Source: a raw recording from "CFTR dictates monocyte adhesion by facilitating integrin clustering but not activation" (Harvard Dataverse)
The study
The authors ask how CFTR, the channel mutated in cystic fibrosis, affects monocyte adhesion and integrins. The flow-chamber collection covers three experiment days, with or without the chemokine CCL2 and with 0, 10 or 50 µM CFTR inhibitor.

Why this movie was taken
It is one field of the CCL2 plus 50 µM inhibitor condition; inhibitor compound and timing are not recorded. 'Rolling' is the assay name, not a description of each cell. Monocytes (source not recorded for this assay; human blood monocytes elsewhere in the study) are in a chamber described in the paper as coated with P-selectin and ICAM-1. Single greyscale panel, transmitted light with DIC-like relief; no fluorescence, and integrins are not labelled. Dark bands at top and bottom appear to be channel walls. Flow is right to left (inferred from motion); shear stress and time since perfusion began are unknown. No addition during the movie is recorded. 512 x 512 px, about 0.97 µm per pixel (inferred). 200 frames, 0.3 s apart, 0 to 59.7 s; every third raw frame is shown, so fast cells may be hard to follow. No registration or shading correction. Cell density differs between fields.

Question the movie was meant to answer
How do monocytes given CCL2 and 50 µM CFTR inhibitor move on, attach to or leave the coated surface under flow?

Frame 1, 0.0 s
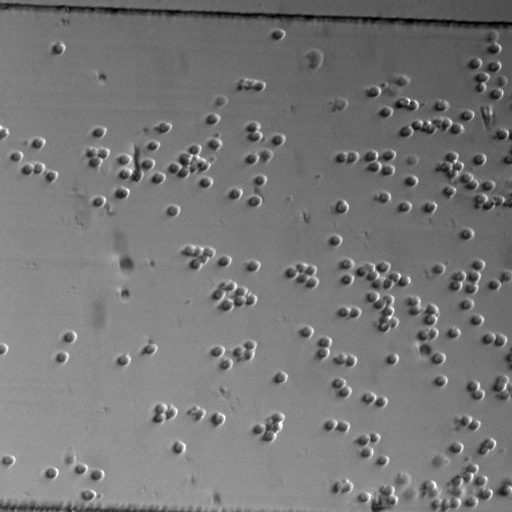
Monocytes are settling the contest between flow drag and adhesion on a surface that mimics inflamed endothelium. In other work, PSGL-1 on microvilli forms fast, short-lived bonds with P-selectin, so cells tether and roll. CCL2 then signals through CCR2, a Gi-coupled receptor, and within seconds drives talin- and kindlin-dependent activation of the integrins LFA-1 and Mac-1, which grip ICAM-1 and stop the cell. CFTR conducts chloride and bicarbonate. Monocytes lacking CFTR adhere poorly; earlier reports proposed weak integrin activation, whereas a recent account describes a failure of integrin clustering with activation intact [PMC13685610]. Blocking CFTR here asks whether arrest still follows CCL2, although one field without its controls cannot answer that alone.

The surface already carries about 220 monocytes, so capture began before the recording. Most are in focus at the wall, round and about 10 µm across, with no obvious spreading, as expected of cells that are rolling or only recently stopped; a still cannot separate these. More than half lie in the upstream third, often in pairs, strings and clumps. Attached cells may be catching passing ones, as happens through L-selectin and PSGL-1 elsewhere, but pre-formed aggregates or patchy coating could do the same. A few blurred cells lie out of the focal plane, and a still cannot show whether they are bound.

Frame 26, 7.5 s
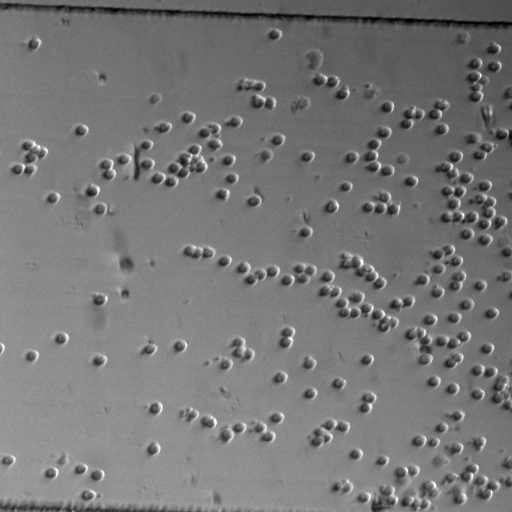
The monocytes now separate into arrested, slowly rolling and released cells, so adhesion varies from cell to cell although all share the same flow, CCL2 and inhibitor. About half of the cells that can be followed, including a group near the lower wall, barely move for 7.5 s, whereas others creep downstream at about 1 to 9 µm/s. The fixed cells have probably engaged ICAM-1 through activated integrins and the movers still depend mainly on P-selectin bonds, but patchy coating could also divide them.

A clump of about nine monocytes in mid-channel creeps at only a few µm/s until 0.9 s, then lifts away at roughly 80-130 µm/s, pauses near 2 s and is almost gone by 2.7 s, leaving one or two cells downstream. Such a sudden loss suggests that a few load-bearing bonds failed together: a clump catches more drag than a single cell, and probably few of its members touch the surface. Meanwhile, arriving cells lengthen a diagonal string from the attached cells, which could reflect cell-to-cell capture or simple pile-up.

Some blurred cells stay put or creep as slowly as rollers, so they are not floating freely and may be held on other cells or the opposite wall.

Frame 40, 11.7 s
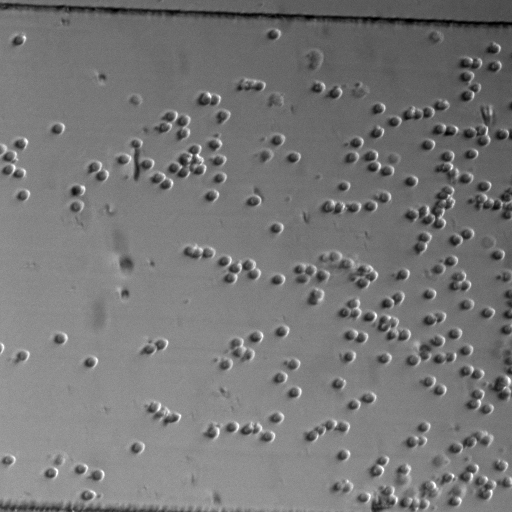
Attached monocytes are now acting as obstacles and partners for moving ones. Near the upper side of the crowded half, a clump of about ten cells arrives at over 100 µm/s, stalls against attached cells from 9.3 to about 10.2 s, and is swept away as blurred streaks by 10.5 s, while most of the cells it hit stay. Held cells can therefore brake a fast clump, but the contacts fail within about a second.

A slower roller group in mid-channel advances at about 6-8 µm/s until its leading cells reach a nearly fixed monocyte, then queue behind it as a row along the flow, so strings can grow by simple pile-up without cell-to-cell bonds. A small aggregate further upstream makes a better case for capture: it drifts in at roughly 35-45 µm/s and stalls against attached cells by 11.1 s. A compact cluster then appears just downstream, probably a fragment the flow tore free. L-selectin-PSGL-1 bonds or mechanical blocking could cause such a stall.

One single monocyte near the downstream edge vanishes within 0.9 s, so release is not limited to clumps; its last P-selectin bonds probably failed together. The group near the lower wall still holds, consistent with integrin-mediated arrest despite the inhibitor, though integrin state is not visible.

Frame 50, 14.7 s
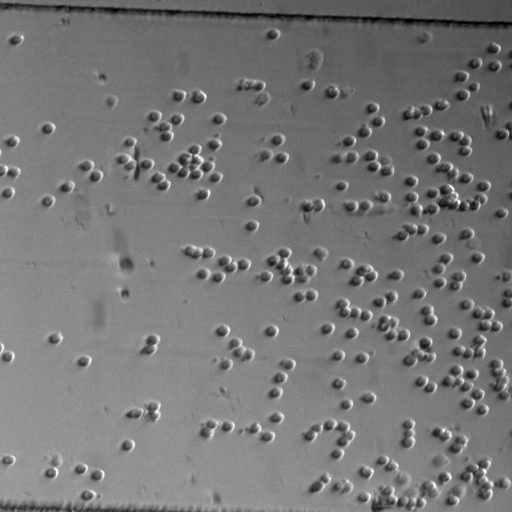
Contact between monocytes is now braking some cells and turning others. In mid-channel, three slightly defocused cells overtake a slow four-cell group at tens of µm/s, join it by 12.3 s, and then advance only a few µm/s. Selectin bonds between cells could do this, but so could simple obstruction. Further upstream, a rolling row closes up against a diagonal string, packing both into a dense cluster.

Contact does not always capture: one monocyte passes a nearly fixed group at about 11 µm/s without stopping. Elsewhere, the trailing cell of a doublet swings round its nearly stationary partner, as expected when drag acts on a pair held through one cell.

Other monocytes stay fixed across the channel, including one whose close neighbour moves at about 4 µm/s. Large-scale coating patchiness is therefore a weaker explanation for arrest than I suggested; cell-to-cell differences in integrin activation or P-selectin binding fit better, though micron-scale patches remain possible.

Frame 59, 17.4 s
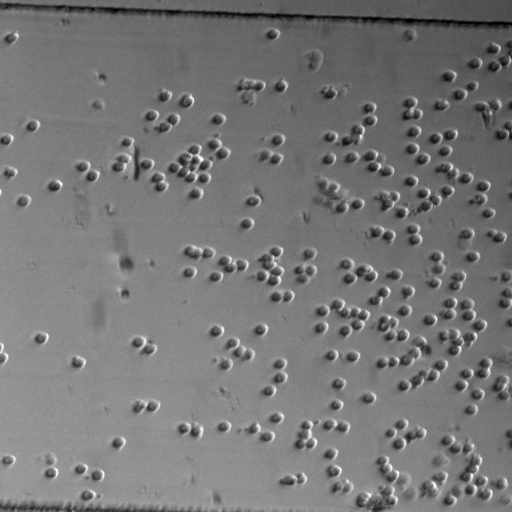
Crowding is now loosening adhesion as well as building clusters. The dense cluster upstream, packed together when the rolling row closed up, does not stand still: it stays compact but works its way forward over slower cells at roughly 20 µm/s until 16.8 s, then breaks by 17.4 s. A small group and a few scattered cells remain near the surface, while a defocused clump, probably the freed part, lies about 75 µm downstream. As cells stack, drag probably rises faster than the number of wall bonds.

Collision may also release cells. Defocused monocytes reach a slow doublet at about 15.6 s, and by 16.2 s both have left that spot as one blurred aggregate. It accelerates to roughly 100 µm/s and passes a fixed single monocyte at 16.5 s. That cell stays put, consistent with firm integrin-ICAM-1 arrest, though the aggregate may have passed over it. Added drag on weak P-selectin bonds could explain the doublet's loss; coincidental release remains possible.

The group near the lower wall is still fixed, while single rollers elsewhere continue at about 5-9 µm/s. Whole-cluster losses therefore say little about integrin activation in individual cells.

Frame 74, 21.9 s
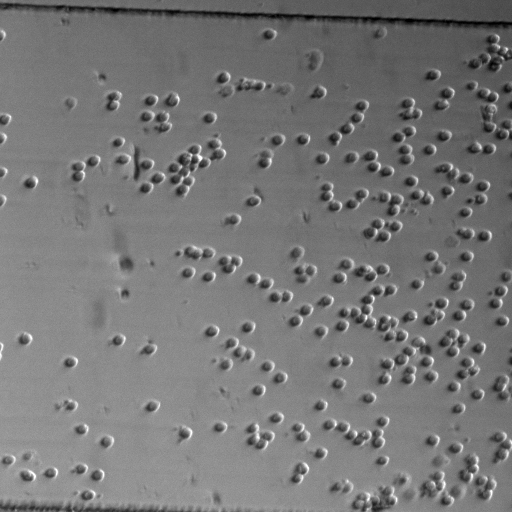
Monocytes are still switching between released, moving and held states. In the crowded middle of the upstream half, two single cells vanish between 17.4 and 18.0 s. A doublet that appears to come from the string just upstream then slides about 40 µm at an uneven 8-25 µm/s and stops by 19.8 s, almost where one of them had been. It moves no more than about 1 µm over the next 2 s, with no cell visibly blocking it. Integrin-ICAM-1 engagement could explain the stop, but so could a long pause on P-selectin. Loss and arrest at nearly the same spot weigh slightly against a fixed sticky patch.

In mid-channel, part of a multilayered group sweeps downstream at roughly 65 µm/s, reaching attached cells at 19.8 s and leaving by 20.4 s, while most of those stay. Collision therefore need not release neighbours. Nearer the lower wall, a compact cluster travels at about 9 µm/s and opens into a row against a fixed pair, another sign that held cells seed strings.

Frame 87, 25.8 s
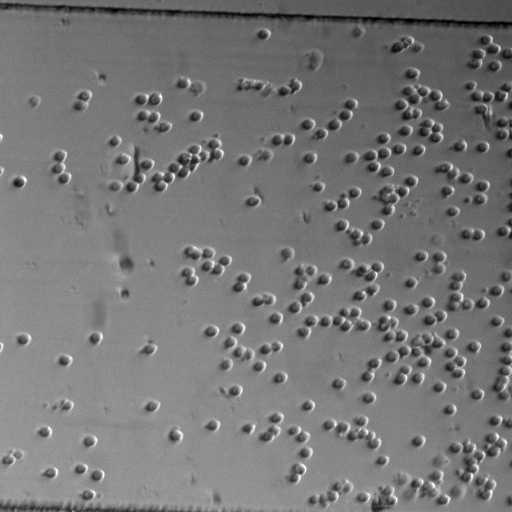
Adhesion is now sorting monocytes within clusters, with anchored members staying while their partners roll off. In the downstream half, the upstream cells of a dense cluster stay fixed while its lower members advance at about 5-7 µm/s, drawing it into a diagonal string. Near the middle of the crowded half, a chain compacts by 24.0 s, then its leading cells peel off in single file at roughly 30 µm/s. Clusters thus unravel as well as pile up, probably because P-selectin bonds turn over in the movers while integrin-ICAM-1 holds others.

Release appears reversible within a fraction of a second. A slow doublet is in place at 24.6 s; by 24.9 s it is gone and a blurred pair with the same spacing lies about 60 µm downstream, beside attached cells. That jump needs at least 200 µm/s, probably near the speed of freely carried cells. The pair then sharpens and creeps at 4-5 µm/s, as expected of new selectin tethers or a catch on its neighbours, although identity across the jump is inferred. A single monocyte vanishes by 22.5 s, while another about 25 µm away never moves, again favouring cell differences or micron-scale patches. Five cells near the lower wall remain fixed, so firm holding persists despite the inhibitor.

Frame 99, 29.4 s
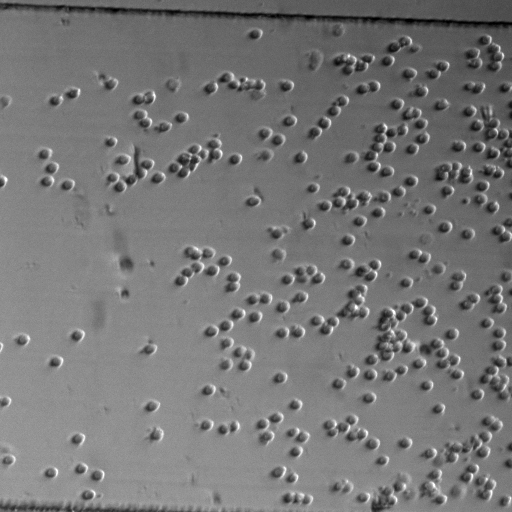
Attached monocytes are catching clumps, but often only briefly, so braking and firm arrest are separate outcomes. Near the upper wall, an aggregate arrives by 26.4 s, slows beside a nearly fixed trio and stays bunched until 28.8 s. By 29.4 s about seven cells lie roughly 50 µm downstream, while the trio remains. The trio probably has stronger wall bonds, perhaps integrin-ICAM-1; the visitors may have been held by P-selectin, cell-to-cell selectin bonds or simple obstruction. Another aggregate, entering mid-channel from upstream, also brakes but is still piled against slow cells.

Elsewhere a dense cluster rolling at about 10 µm/s closes on a trio creeping at about 2 µm/s, again lengthening a row by unequal speeds. Just below it, part of a small group breaks off after 28.2 s and moves at roughly 40-60 µm/s, leaving a slowly rolling member behind. Fixed cells near the lower wall persist, so firm holding continues alongside this turnover.

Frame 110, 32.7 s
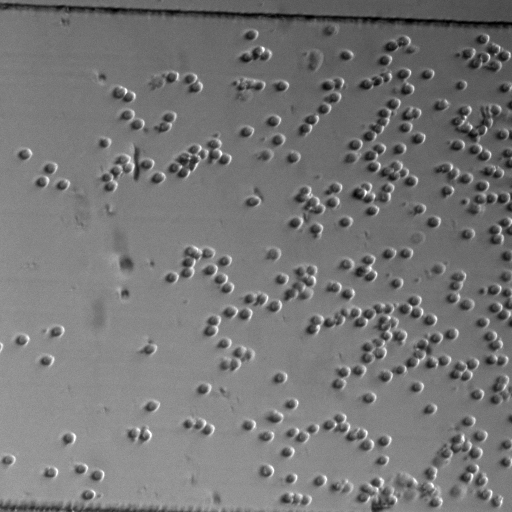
Fixed monocytes are now repeatedly halting clumps that then escape, so one cluster can pass through several short captures. In the crowded half, a tight cluster spreads into a chain by 30.6 s and bunches against an almost fixed single cell by 31.2 s. It stays bunched until about 32.1 s, then much of it slips roughly 15-20 µm onward to meet the next slow cells. The single cell holds throughout, so its wall bonds, perhaps integrin-ICAM-1, outlast the contact.

Lower in mid-channel, another cluster travels at about 20 µm/s and merges with a slow group. Beside it, a blurred clump is briefly visible at 30.0 s and gone by 30.6 s, probably shed by the dense cluster there; remaining cells string out toward a nearly fixed pair. Near the upper wall, part of the group last seen leaving the trio averages nearly 30 µm/s, so that braking was temporary.

Several cells near the lower wall remain fixed despite the inhibitor, while a nearby single cell rolls at about 6 µm/s.

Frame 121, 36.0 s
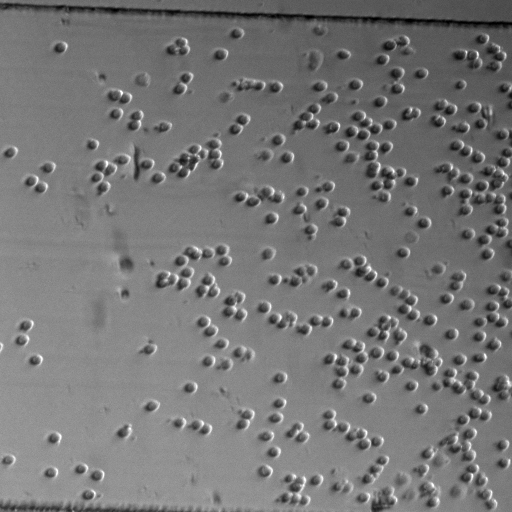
[36.0 s] One slow monocyte can briefly dam a whole row, yet it cannot hold the row against flow. In mid-channel, the row's upstream cells rush downstream, partly defocused as if riding over others, and by 33.9 s are packed behind a leader creeping at about 2-3 µm/s. The pack stays bunched for over a second, then much of it slips past by 36.0 s, leaving the leader and two cells just upstream. The leader's wall bonds probably outlast the weaker contacts within the pack.

Nearer the upper wall, clump members reach the single cell that held an earlier cluster; it again stays put, consistent with integrin-ICAM-1 arrest. A monocyte also appears alone in the sparse downstream area by 35.4 s and lingers, so capture or recapture does not require a neighbour.

Far downstream, another single monocyte creeps at first, then covers about 25 µm after 34.8 s, as if P-selectin bonds briefly failed. Its fixed neighbour and five cells near the lower wall do not move.

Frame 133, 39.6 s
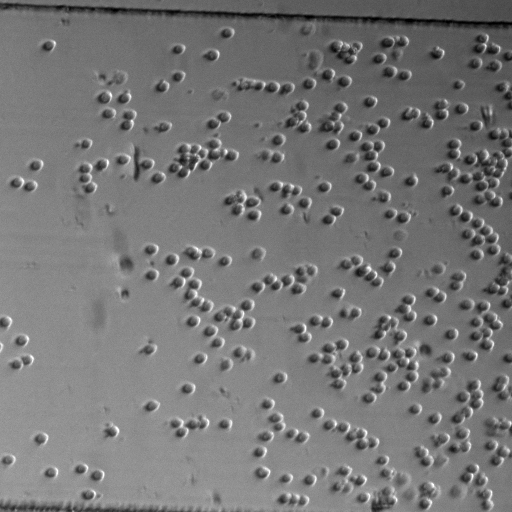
[39.6 s] Isolated monocytes keep rolling at a steady pace, while those in the crowded half move in a stop-and-go relay between slower cells. In mid-channel, two cells leave a group and cover about 50 µm within 0.6 s, then stop against a slow pair. By 37.8 s three cells of this foursome have gone on, slightly blurred, to the next slow group, leaving one original cell creeping at about 2 µm/s. That cell probably has the stronger wall bonds; its visitors were only briefly obstructed or held by selectins.

Near the upper wall, a fast clump passes the nearly fixed trio and by 38.4 s bunches around the next cell downstream, still there at 39.6 s. Elsewhere, a monocyte arrives beside a slow single by 37.2 s and stays, both creeping at about 2 µm/s.

Several sparse downstream cells share a speed of 3-4 µm/s, as expected for steady P-selectin bond turnover. Five cells near the lower wall remain fixed, consistent with integrin-ICAM-1 arrest persisting in some cells despite the inhibitor.

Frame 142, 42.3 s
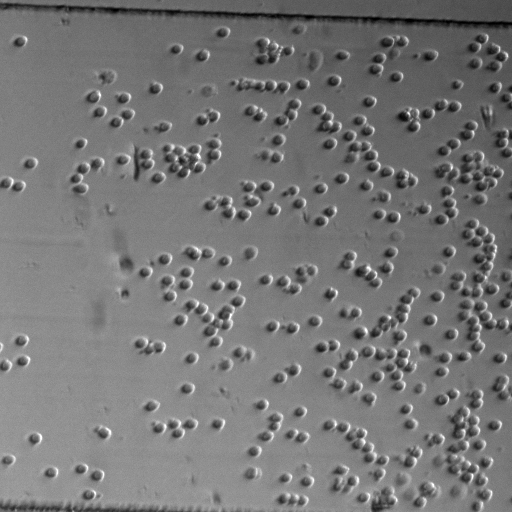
A clump of monocytes picks up a rolling cell as it moves and then brakes, so anchors can be collected on the way as well as met in place. Near the upper wall, the clump bunched around a slow cell stays there until about 40.5 s, then leaves at roughly 50-70 µm/s. By 40.8 s it reaches a single monocyte that had been rolling just ahead and sweeps it up; from 41.4 s the whole group moves at about 20 µm/s or less and opens out, with no further attached cell visible ahead. The collected roller's P-selectin bonds may slow the group, or the clump's own members may be touching the surface and sharing the drag. One monocyte stays behind, creeping at only a few µm/s, and was probably the earlier anchor.

In the crowded half, a defocused group near the lower wall reaches slow cells by 40.2 s, sharpens and brakes, as if settling toward the surface. Further up, faster monocytes close on slower ones, building a chain across the flow, so unequal speeds still drive clustering.

Five monocytes near the lower wall remain fixed, consistent with persistent integrin-ICAM-1 arrest despite the inhibitor, while most moving cells in the sparse downstream region roll at about 1-5 µm/s.

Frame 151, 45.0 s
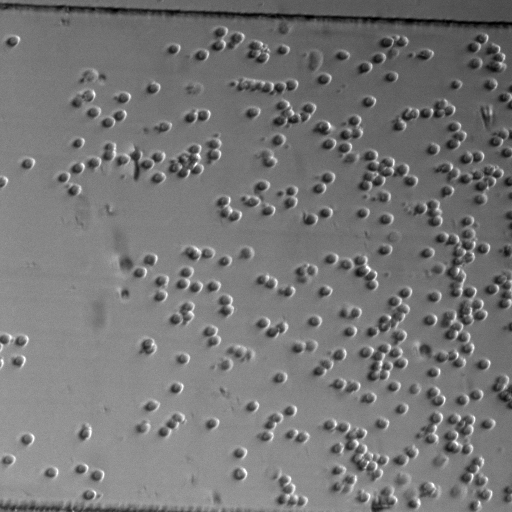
Monocytes within one clump now show different grips on the wall. Near the upper wall, the clump that had swept up a roller and slowed unravels: its leading cells cover about 40 µm and bunch by 44.1-45.0 s beside a slow single cell, while the rear cells trail, the hindmost at about 2 µm/s. That supports some members having their own wall bonds, probably to P-selectin, whether newly made or brought by the collected roller.

Nearer mid-channel, several cells leave a dense cluster and bunch around a fixed monocyte downstream, which does not shift as a doublet gets past it. Its integrin-ICAM-1 bonds probably carry the load.

In the crowded half, a clump moving at nearly 50 µm/s slows to about 15 µm/s as it piles into a diagonal string near the lower wall. The string's leading pair stays fixed, so impact again brakes the visitors without dislodging those holders.

Five isolated cells near the lower wall remain fixed despite the inhibitor, while other sparse cells roll at about 1-5 µm/s.

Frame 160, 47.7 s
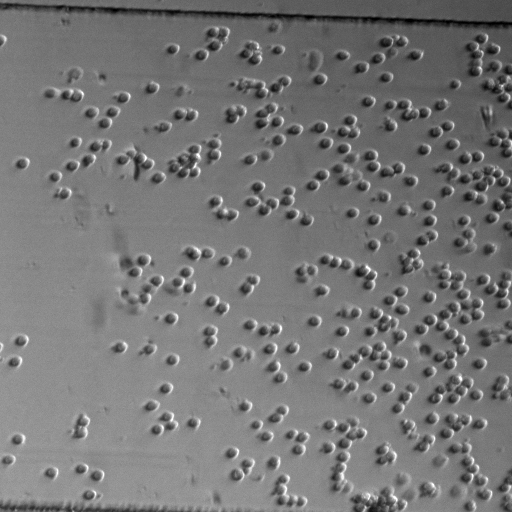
[47.7 s] Monocytes that pile onto held neighbours are again shed without dislodging the anchors. The visitors stacked on the diagonal string near the lower wall break loose, defocused, after 45.6 s at over 100 µm/s; by 46.8 s several have bunched around two slow cells downstream. The string's leading pair never shifts, consistent with integrin-ICAM-1 arrest.

In the crowded half, cells peel from a tall string and by 46.8 s gather round a single roller. The compact cluster then creeps at roughly its leader's earlier 5 µm/s, so that cell's bonds may set the pace. Downstream, a doublet splits: one member goes about 25 µm, the other stays, showing unequal grips within a pair.

A dense clump also lodges at the lower channel wall by 47.4 s, around material already stuck there. That is probably mechanical trapping, so it should not count as adhesion.

Five sparse cells near that wall remain fixed despite the inhibitor, while others roll at about 2-4 µm/s.

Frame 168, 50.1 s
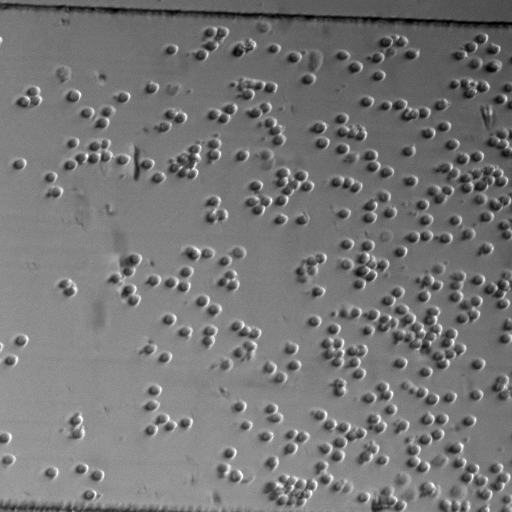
[50.1 s] The clump of monocytes caught on material at the lower wall breaks free, which confirms that the material held them only briefly. After 48.0 s most of its cells shift about 80 µm downstream, reach a short string already at the surface by 48.6-48.9 s, and bunch there. The resulting cluster of roughly 15 cells then creeps at no more than a few µm/s, so the string probably supplies the wall bonds, with crowding or selectin contacts retaining the visitors.

In the crowded half, a tall cluster packs together by 48.9 s, holds through 49.2 s and is gone by 49.8 s. Blurred cells meanwhile reach a slow group about 90 µm downstream, probably including its fragments.

Release and recapture also occur on open surface. A small group, probably shed from mid-channel, appears in bare space by 48.0 s and moves little until 49.2 s, before creeping on, as expected of renewed P-selectin tethering.

The same five sparse cells near the lower wall stay fixed despite the inhibitor, while a neighbour rolls at about 5 µm/s.

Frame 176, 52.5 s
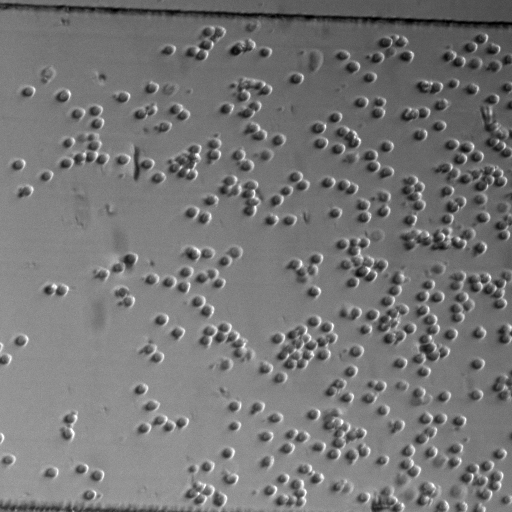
[52.5 s] Held monocytes again seed clusters that their wall bonds can only partly support. In the crowded half, a mobile group runs up against a slow single cell by 51.0 s and strings out behind it. Defocused cells, probably shed from the dense diagonal cluster just upstream, then pile on, and by 52.2 s about 18 cells form a compact mass that barely shifts to 52.5 s. Further upstream, another clump stacks onto a slow row by 52.2 s.

The cluster near the lower wall splits instead: about half its cells leave, blurred, at roughly 120 µm/s after 51.0 s and bunch near slow cells about 80 µm downstream, while about seven remain. This supports the idea that only some members had strong wall bonds.

Partners also part in the sparse region: two members of a trio vanish between 51.3 and 51.6 s with no visible collision, while the third creeps at about 2 µm/s, probably on P-selectin.

The five cells near the lower wall remain fixed despite the inhibitor.

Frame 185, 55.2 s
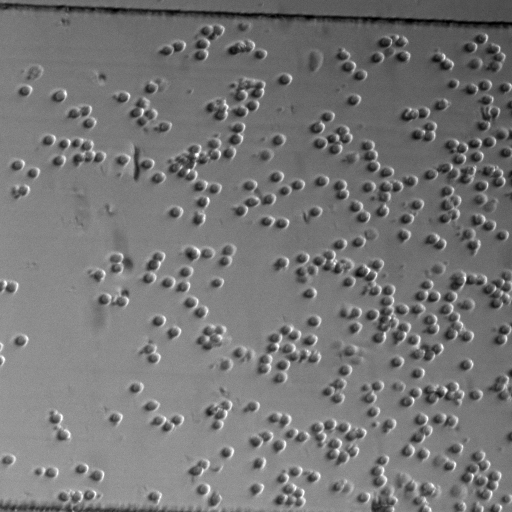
[55.2 s] Monocytes held mainly within clusters are being lost almost at once, while anchored members barely move. The 18-cell mass loses much of its bulk between 52.5 and 52.8 s; the rest opens into a loose string, but one cell at its rear and another beside it hold position. Probably only some members had their own strong wall bonds. A dense row further up also breaks in that interval, and streaks then cross the channel along its line downstream, suggesting that some cells returned to fast flow.

Recapture still follows release. Cells shed from a stacked group nearer the lower wall travel about 75 µm by 54.3 s, then bunch around a single roller moving at about 3 µm/s. Further upstream, a defocused clump brakes from 54.0 s and opens into a row.

The five cells near the lower wall remain fixed despite the inhibitor. Two visitors now lie just downstream of one, so its firm hold, consistent with integrin-ICAM-1 arrest, survived close passage.

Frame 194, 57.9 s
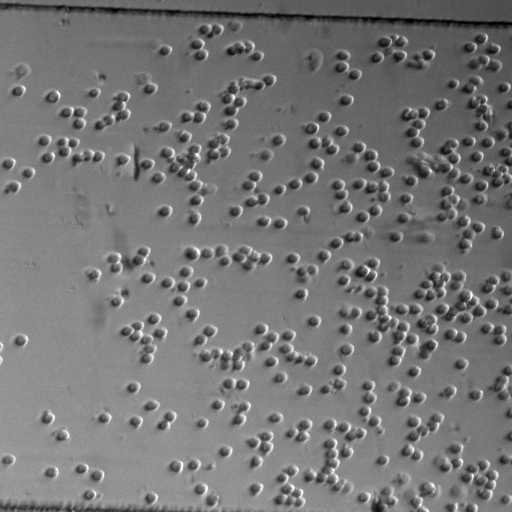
Firmly held monocytes are outlasting their visitors again, this time in the sparse region. Of three cells in a row along the lower wall, the two visitors lift, blurred, by 56.4 s and are gone by 56.7 s, while the fixed cell just upstream stays put. All five long-held cells remain, consistent with integrin-ICAM-1 arrest persisting despite the inhibitor, although a very long-lived P-selectin hold cannot be excluded.

The cluster around a single roller also proves brief. It stays bunched until 56.1 s, then most of its cells leave together, blurred, and pass a long-fixed monocyte at 56.4 s without moving it; the roller itself creeps on at a few µm/s. Just above, a second pack shows the relay again: it leaves its slow cells by 55.8 s, pauses against another slow cell and bunches around the next slow cells downstream by 56.4 s. The visitors' own wall bonds were probably weak in both packs. In mid-channel, a blurred clump travels at about 55 µm/s or more and lines up behind slow cells by 57.6 s.

In the crowded half, an aggregate stacks onto slow cells from about 57.0 s, then partly tears free by 57.9 s. Nearby, a chain instead packs into a group whose leading members barely shift. Isolated rollers continue at about 2-4 µm/s.

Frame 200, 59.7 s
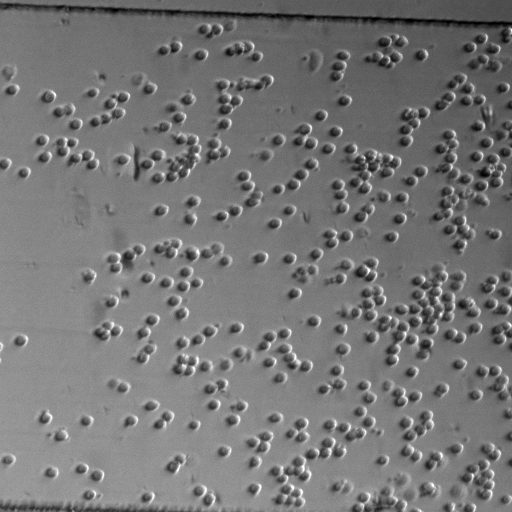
[59.7 s] The recording ends with firm arrest, rolling, release and recapture still coexisting among the monocytes. In mid-channel, a clump runs along a row at roughly 60-80 µm/s and by 58.5 s stacks against its fixed leading cell. Several visitors have slipped past by 59.4 s, yet the leader has not moved, consistent with integrin-ICAM-1 bonds outlasting contacts within the clump.

Below it, another cluster breaks up after 58.5 s. A blurred foursome sharpens by 59.4 s and slows to a few µm/s with no cell just ahead, probably returning to the wall on new P-selectin bonds. In the crowded half, a fast clump likewise packs around slow cells by 58.8 s and remains there.

All five reference cells near the lower wall end where they began, while sparse rollers cover about 2-10 µm/s. CCL2-treated monocytes can therefore hold firmly despite the inhibitor, but whether fewer do so needs the control fields.

